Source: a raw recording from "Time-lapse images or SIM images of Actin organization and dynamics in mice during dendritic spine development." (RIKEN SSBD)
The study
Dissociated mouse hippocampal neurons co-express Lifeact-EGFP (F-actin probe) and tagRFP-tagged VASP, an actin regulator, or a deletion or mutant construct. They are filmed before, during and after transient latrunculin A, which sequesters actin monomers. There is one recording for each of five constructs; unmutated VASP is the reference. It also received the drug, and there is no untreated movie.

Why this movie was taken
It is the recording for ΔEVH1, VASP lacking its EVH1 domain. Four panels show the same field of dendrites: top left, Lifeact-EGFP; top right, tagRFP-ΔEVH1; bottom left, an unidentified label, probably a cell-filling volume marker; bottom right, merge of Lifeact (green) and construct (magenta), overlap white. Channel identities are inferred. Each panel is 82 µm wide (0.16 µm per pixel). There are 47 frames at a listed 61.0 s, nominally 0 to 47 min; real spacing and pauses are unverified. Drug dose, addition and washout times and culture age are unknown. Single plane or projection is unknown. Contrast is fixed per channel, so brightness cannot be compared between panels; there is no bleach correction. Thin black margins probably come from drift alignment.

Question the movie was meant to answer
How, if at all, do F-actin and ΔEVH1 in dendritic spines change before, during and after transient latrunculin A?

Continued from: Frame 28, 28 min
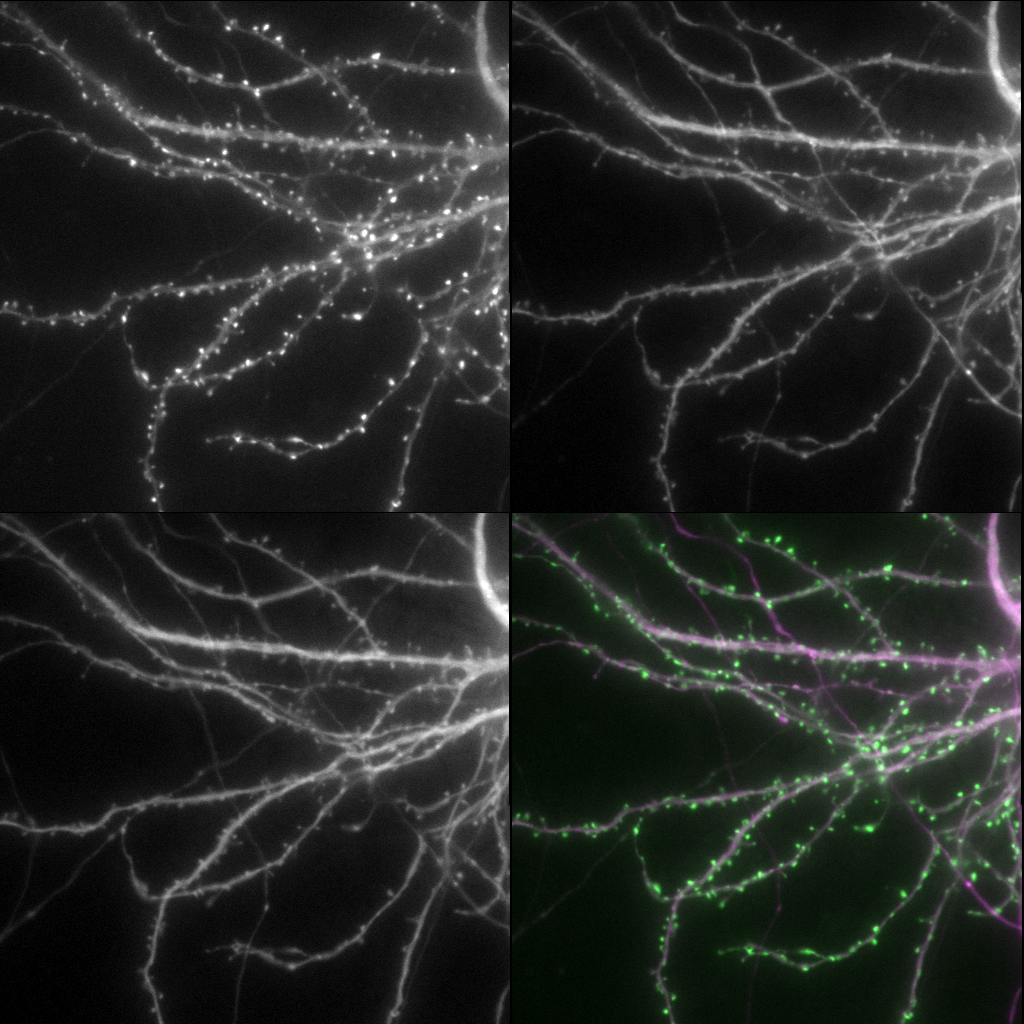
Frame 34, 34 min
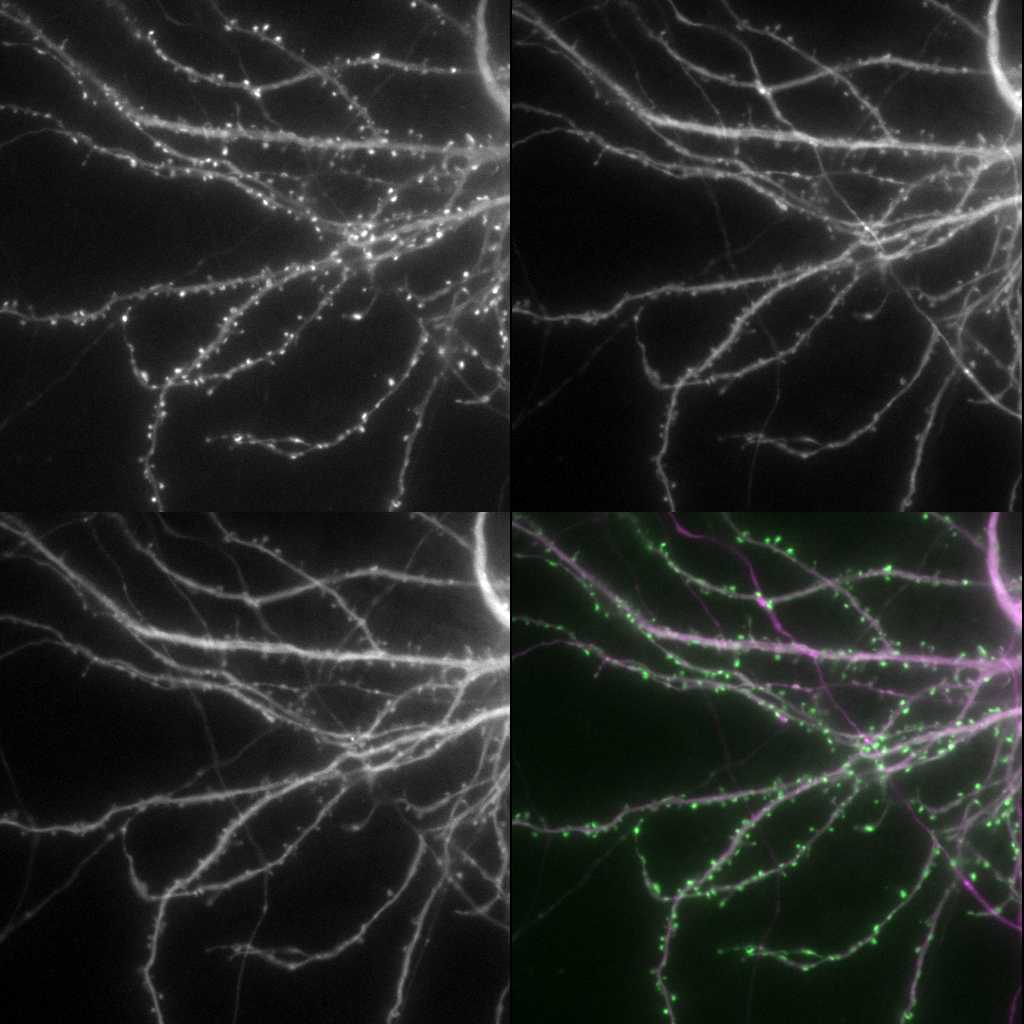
Spine F-actin has reached an apparent plateau. Nearly every Lifeact-rich head present at 28 min remains at the same site at 34 min, with no broad second wave of refilling, so assembly and disassembly are probably close to balance again. The brightest heads dim by about 8%, but the typical head keeps its Lifeact-to-volume ratio and the shafts do not dim. General bleaching therefore explains it poorly; a small loss from the most actin-rich heads, or a focus change, is likelier. Stable positions do not mean static filaments, because turnover inside each head is invisible here.

ΔEVH1 still fills shafts and weakly outlines heads, with a steady slight excess over the probable volume marker. Sustained F-actin thus produces no delayed recruitment, as expected if strong enrichment needs EVH1 docking.

In the axon-like process, ΔEVH1-rich swellings keep rearranging: one appears just before a dendrite crossing at 33 min and one sits at it by 34 min, consistent with about 4 µm of transport if they are the same swelling.

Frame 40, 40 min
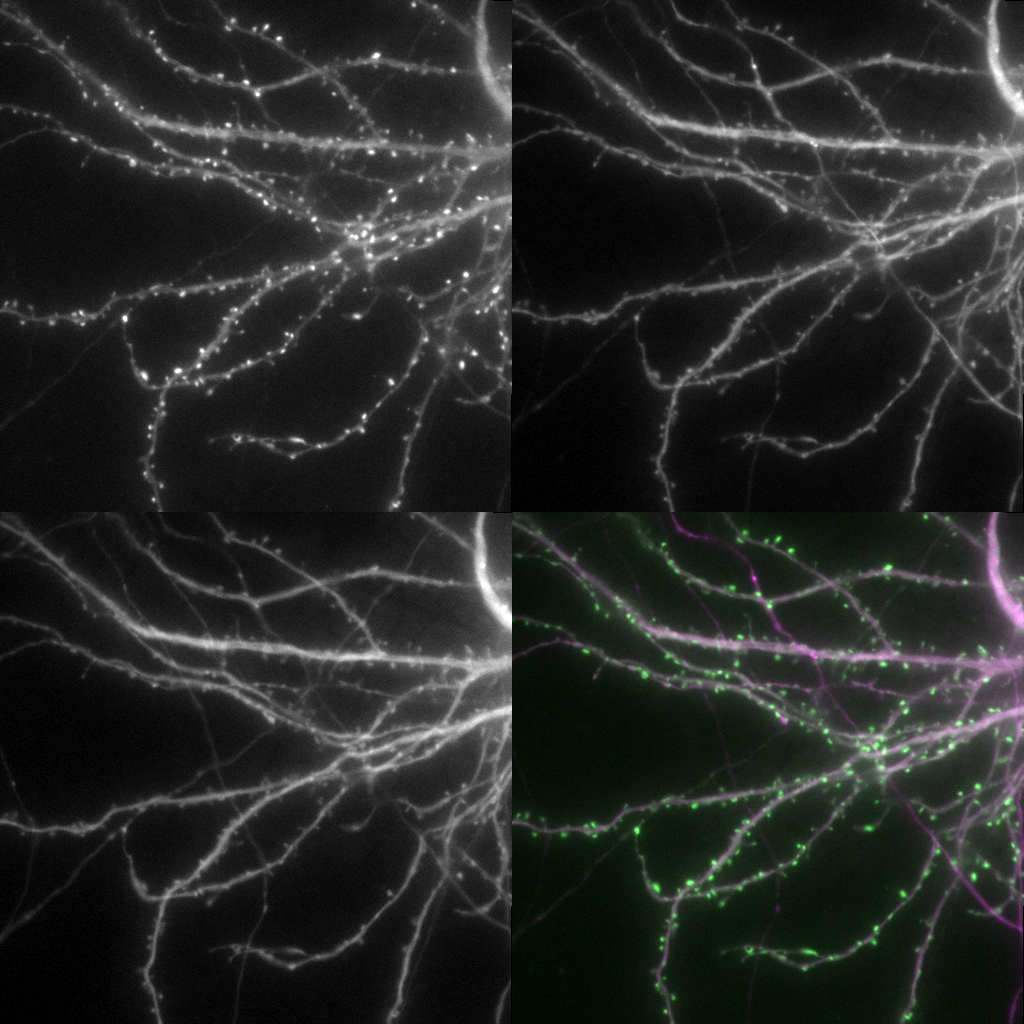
Spine F-actin holds its plateau. Nearly every Lifeact-rich head present at 34 min stays at the same site through 40 min, with no new wave of filling or loss. Lifeact in heads relative to volume does not change, so assembly and disassembly are probably still close to balance. About twenty minutes after fast regrowth began, the recovered actin is therefore stable rather than a brief rebound, at about the baseline density.

ΔEVH1 still fills shafts and only weakly outlines heads, little more than the volume marker does, extending the case against delayed recruitment.

The axon-like process remains the most active structure. ΔEVH1-rich swellings at the upper dendrite crossing and farther along toward the lower dendrites are gone by 35 min. A new one sits near the thick dendrite crossing from 35 to 39 min and is gone by 40 min, when another stands just before the upper crossing. This mix of brief and longer-lived swellings suggests moving cargo or cytoplasm that sometimes pauses for several minutes.

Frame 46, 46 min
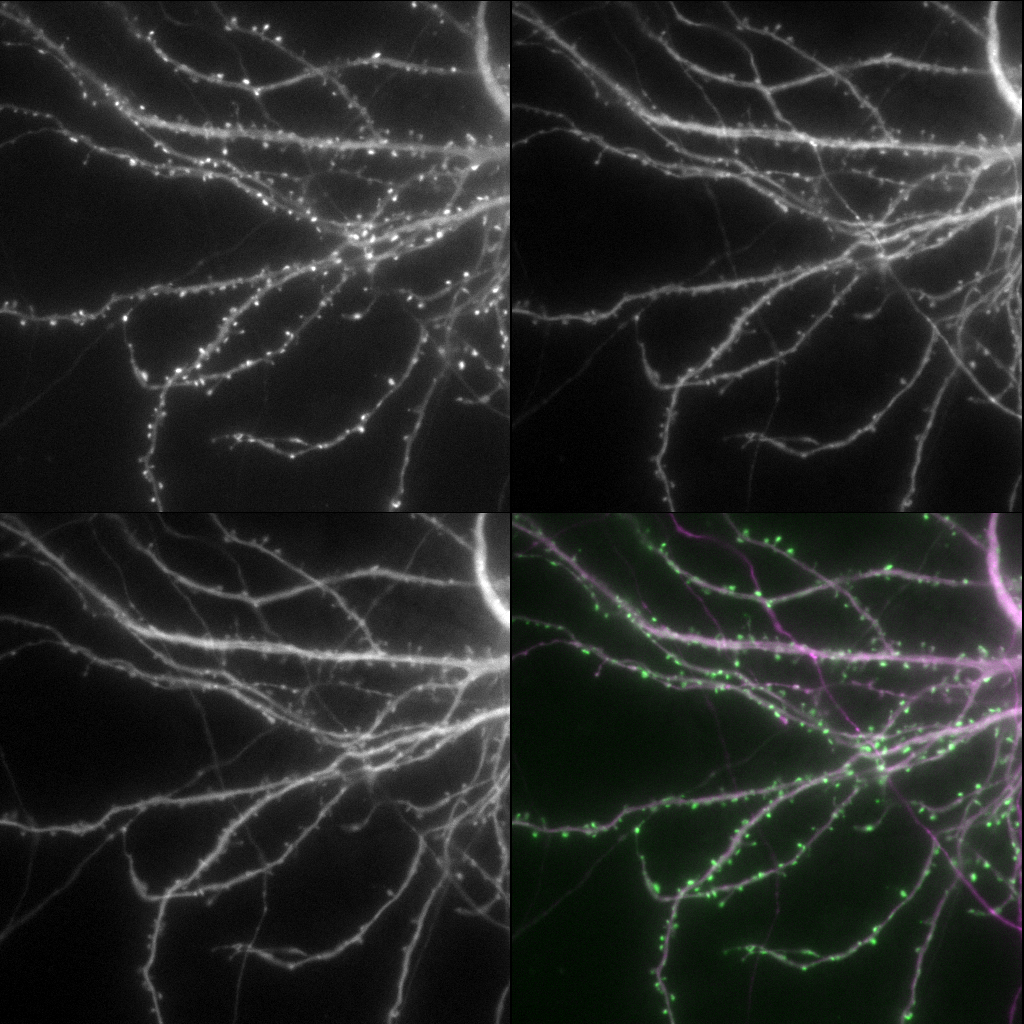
Spine F-actin stays on its plateau. Nearly every Lifeact-rich head present at 40 min keeps its site at 46 min, and the only general change is a drift of up to a tenth in Lifeact relative to volume. The shafts do not dim, so a small net loss of filaments from heads fits at least as well as bleaching. About 25 minutes after fast regrowth began, actin assembly in the retained spines is probably close to balance, without delayed collapse or overgrowth.

ΔEVH1 still fills shafts and weakly outlines heads, with the same slight excess over volume. Across loss, regrowth and plateau its only clear response is the small enrichment that built up between 12 and 20 min and fell back as F-actin returned. It never matches the large swings of spine F-actin, consistent with strong enrichment requiring EVH1 docking while weaker binding remains.

In the axon-like process, the ΔEVH1-rich swelling before the upper dendrite crossing is gone by 41 min, and another appears far along the process at 43 min and fades by 44 min. None lodges at the thick dendrite crossing in this interval, so the earlier stay there was a pause rather than a fixed varicosity.

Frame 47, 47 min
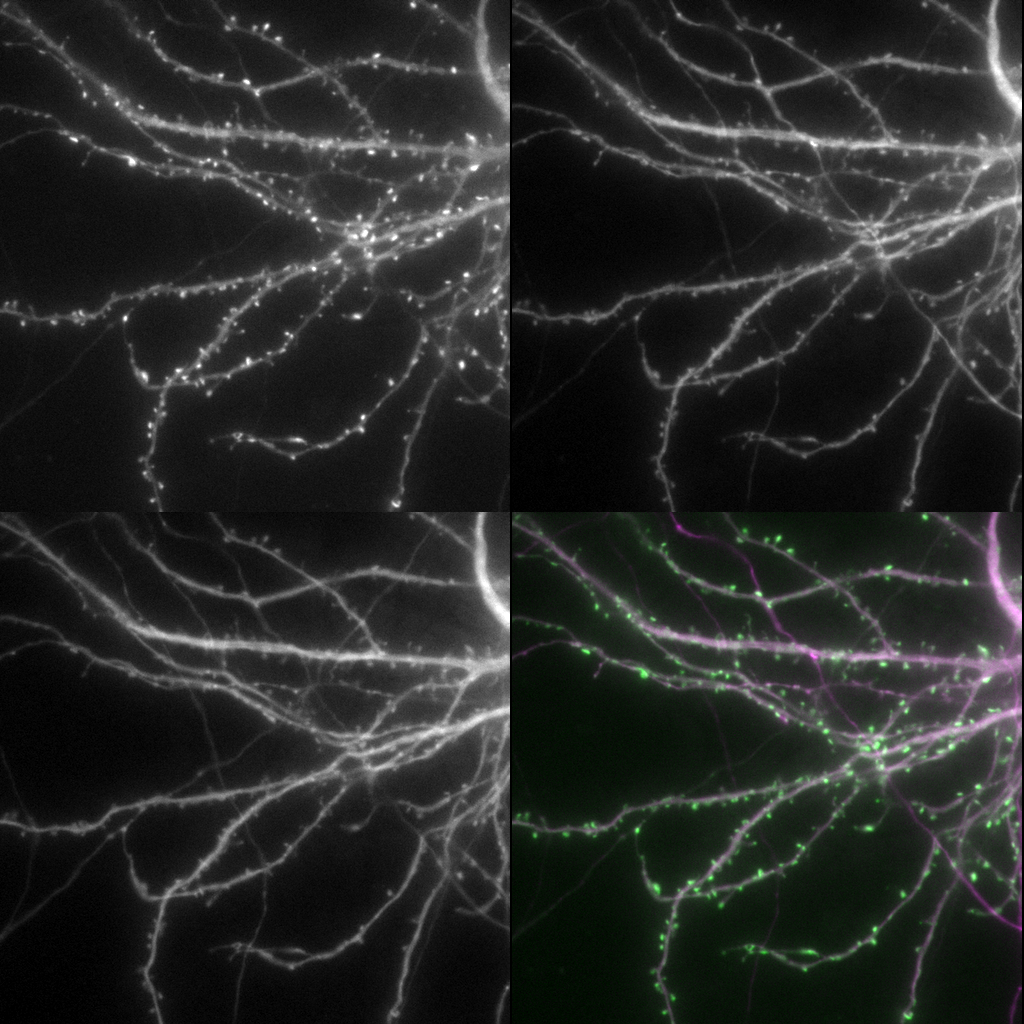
Spine F-actin ends the recording on its plateau. Over this last nominal minute nearly every Lifeact-rich head keeps its site, with no general refilling or loss, so actin assembly and disassembly in the spines are probably still close to balance. In the fine process beside one dendrite tip, a short Lifeact-rich segment brightens, but only back to about its level at 40 min after dipping over the preceding minutes, and the construct and volume signals rise there too. Scattered heads elsewhere brighten the same way, so this is better read as flicker, movement or a focus shift than as local actin build-up.

ΔEVH1 still fills shafts and weakly outlines heads, little more than the volume marker does.

In the axon-like process, a ΔEVH1-rich swelling becomes more distinct well before the upper dendrite crossing, while the thick dendrite crossing carries no clear swelling, consistent with continuing intermittent transport.

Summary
Dendritic spines hold a dense, rapidly renewed actin network, which latrunculin A drains by sequestering monomers. From 0 to 2 min, Lifeact marks F-actin-rich spines along nearly every dendrite, while ΔEVH1 fills the shafts. F-actin starts to slip at 3 min, and by 4 min Lifeact has left almost all spine heads and become diffuse. Many protrusions remain as slightly smaller stubs, probably held by membrane, adhesion or postsynaptic scaffold. A field jump and background rise near 10 min probably mark washout. Between 12 and 19 min F-actin creeps back by about a sixth, and ΔEVH1 becomes weakly enriched in heads. At 20 to 22 min F-actin surges, many heads refill at retained stubs, and spine volume recovers with it. Lifeact relative to volume reaches its baseline value near 24 min and holds to 47 min with a slight late decline, suggesting that assembly and disassembly are near balance. ΔEVH1 falls back to a slight excess over volume.

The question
The movie answers it largely. For F-actin, Lifeact in heads relative to the volume marker (each as head over shaft) is about 2.1 to 2.2 at baseline, 1.07 under the drug, 1.26 at 18 min, 2.05 at 22 min and 2.0 to 2.3 on the plateau, so recovery is essentially complete on average. Drug timing is inferred and hidden pauses are possible, so the rates are uncertain. ΔEVH1 on the same scale goes from 1.09 to about 1.02 under the drug, peaks near 1.26 at 20 min and settles at 1.1 to 1.2: a small, transient response beside the large F-actin swing. In the unmutated VASP recording the same ratio goes from about 1.3 to 1.2 under the drug, peaks at 1.8 as regrowth starts, and settles at 1.4 to 1.6, with punctate VASP staying in the dendrites while F-actin is lost. EVH1 docking therefore seems to be needed for strong enrichment, but not for the weak transient one. The volume marker is itself unidentified, and one field per construct gives no replication.

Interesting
1. ΔEVH1 gathers weakly in spines before most F-actin returns. VASP does the same more strongly, whereas the ΔEVH2 recording stays near 1.1 to 1.2 throughout. EVH2 might bring VASP to assembly sites as monomers are freed, with EVH1 strengthening its hold. Confidence is moderate for the rise and low for the mechanism; the construct's shaft signal dims during the same minutes. Test with replicates, an untreated control and tagRFP alone.

2. Spine stubs outlast their actin and refill in place: about three quarters of the starting puncta have a recovered one within 0.5 µm. Synaptic adhesion or scaffold might preserve sites for reassembly. I am fairly sure they persist, but the mechanism is a guess. Test by imaging PSD-95 and presynaptic markers during the drug, and by disrupting adhesion.

3. Recovery is uneven. Puncta on the thick upper dendrite regain about 90% of their starting Lifeact contrast and two of the brightest only about half, while lower dendrites regain or slightly exceed theirs. Actin may redistribute between sites. Confidence is moderate; focus and probe bleaching could contribute. Test by tracking volume-normalised Lifeact per spine, with untreated controls.

